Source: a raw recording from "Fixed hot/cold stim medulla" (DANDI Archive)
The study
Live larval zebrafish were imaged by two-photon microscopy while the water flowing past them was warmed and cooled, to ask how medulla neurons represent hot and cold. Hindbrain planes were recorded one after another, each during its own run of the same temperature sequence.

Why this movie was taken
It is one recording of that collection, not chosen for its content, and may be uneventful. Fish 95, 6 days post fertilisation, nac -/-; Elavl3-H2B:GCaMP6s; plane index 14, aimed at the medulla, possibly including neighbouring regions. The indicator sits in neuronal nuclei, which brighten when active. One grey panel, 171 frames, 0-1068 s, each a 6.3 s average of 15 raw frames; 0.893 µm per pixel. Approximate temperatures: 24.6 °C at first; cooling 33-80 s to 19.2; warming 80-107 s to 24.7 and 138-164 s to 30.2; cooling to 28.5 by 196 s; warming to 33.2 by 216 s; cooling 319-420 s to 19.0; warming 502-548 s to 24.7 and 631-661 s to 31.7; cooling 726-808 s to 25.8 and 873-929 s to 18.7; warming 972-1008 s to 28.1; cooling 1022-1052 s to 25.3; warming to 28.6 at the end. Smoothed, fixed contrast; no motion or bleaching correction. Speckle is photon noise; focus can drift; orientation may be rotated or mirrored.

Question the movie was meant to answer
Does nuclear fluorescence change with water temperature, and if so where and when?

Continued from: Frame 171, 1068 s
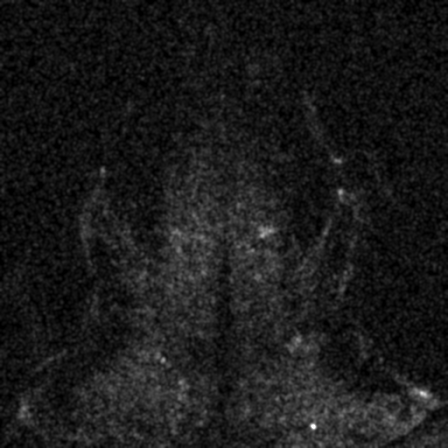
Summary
Medulla neurons receive temperature information that begins in the skin, and H2B-GCaMP6s reports their spiking as slow rises in nuclear calcium. Nuclei in paired midline clusters brightened during the first cooling (44-94 s), and broad-end neurons joined by 69-88 s. Many dimmed during rewarming, reaching pre-cooling levels by 107 s. Cluster nuclei re-emerged modestly during cooling from heat (327-390 s), while the water was still warm. Several stayed bright through the 19 °C hold to 503 s and faded during rewarming by 553 s. Cooling from 31.7 °C raised cluster activity by 773-798 s, and it mostly decayed afterwards. The last large cooling recruited both regions by 917 s, with many nuclei lasting to 967 s. Two small coolings in warm water lit the same broad-end nuclei on one side (182-188 and 1036-1049 s). Together these suggest some neurons signal falling temperature and others sustained cold. The imaged section itself moved with temperature, returning to similar skin patterns in each cold period, so focus and temperature are partly confounded.

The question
Yes, in part. Nuclear fluorescence changes with temperature in selected neurons, most consistently with cold: in both midline clusters and, usually later, at the broad end (44-94, 390-503 and 892-967 s). Focus alone does not explain it. With similar skin patterns, cluster nuclei were about twice as bright near 18.5 °C (477-502 and 942-974 s) as near 23-25 °C (835-892 s). They dimmed within 13 s of rewarming at 515 s, before the skin pattern changed much. Responses to falling temperature in warm water are less secure, because the section shifted during those ramps (327-352 and 754-798 s); the repeated small-cooling response at the broad end is the best case. Bursts during warming (144-151, 641-647 and 993-1005 s) may be warming responses, but one with a similar layout to those at 151 and 1005 s occurred at 597 s in steady water. Tissue between the bright nuclei also brightened in cold, so some of the change is shared. Uncorrected drift, bleaching and a single run prevent cell-by-cell classification.

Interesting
1. A lateral row toward the tapering end built up during cooling from heat (327-352 s), faded during the cold hold (446-490 s) and reappeared in the next cooling from heat (779-791 s). It could signal relief from heat, or prepare a change in swimming. Confidence is low, because the section passed through the same depth both times. Motion-corrected volumes, with equal cooling steps from hot and neutral water, would test this.

2. Bilateral bursts came without warming: a single-frame one at 597 s near 25 °C and slower ones late on hot plateaus (276 and 710 s). Swim attempts, arousal or accumulated heat could explain them. I am fairly confident the 597 s burst and the 710 s rise are real firing, since the skin pattern held, but not of their cause. Recording tail motor nerves during holds of varied temperature and length would separate these.

3. One broad-end nucleus is intensely bright in most frames from about 40 s to the end, including 729 and 1068 s, dimming mainly when the section shifts. It could be tonically active, rich in indicator, or unhealthy with high calcium. I am fairly sure of its persistence but not of its cause. A calcium-insensitive nuclear marker would reveal high expression, silencing its firing would test tonic activity, and a cell-death stain would test health.

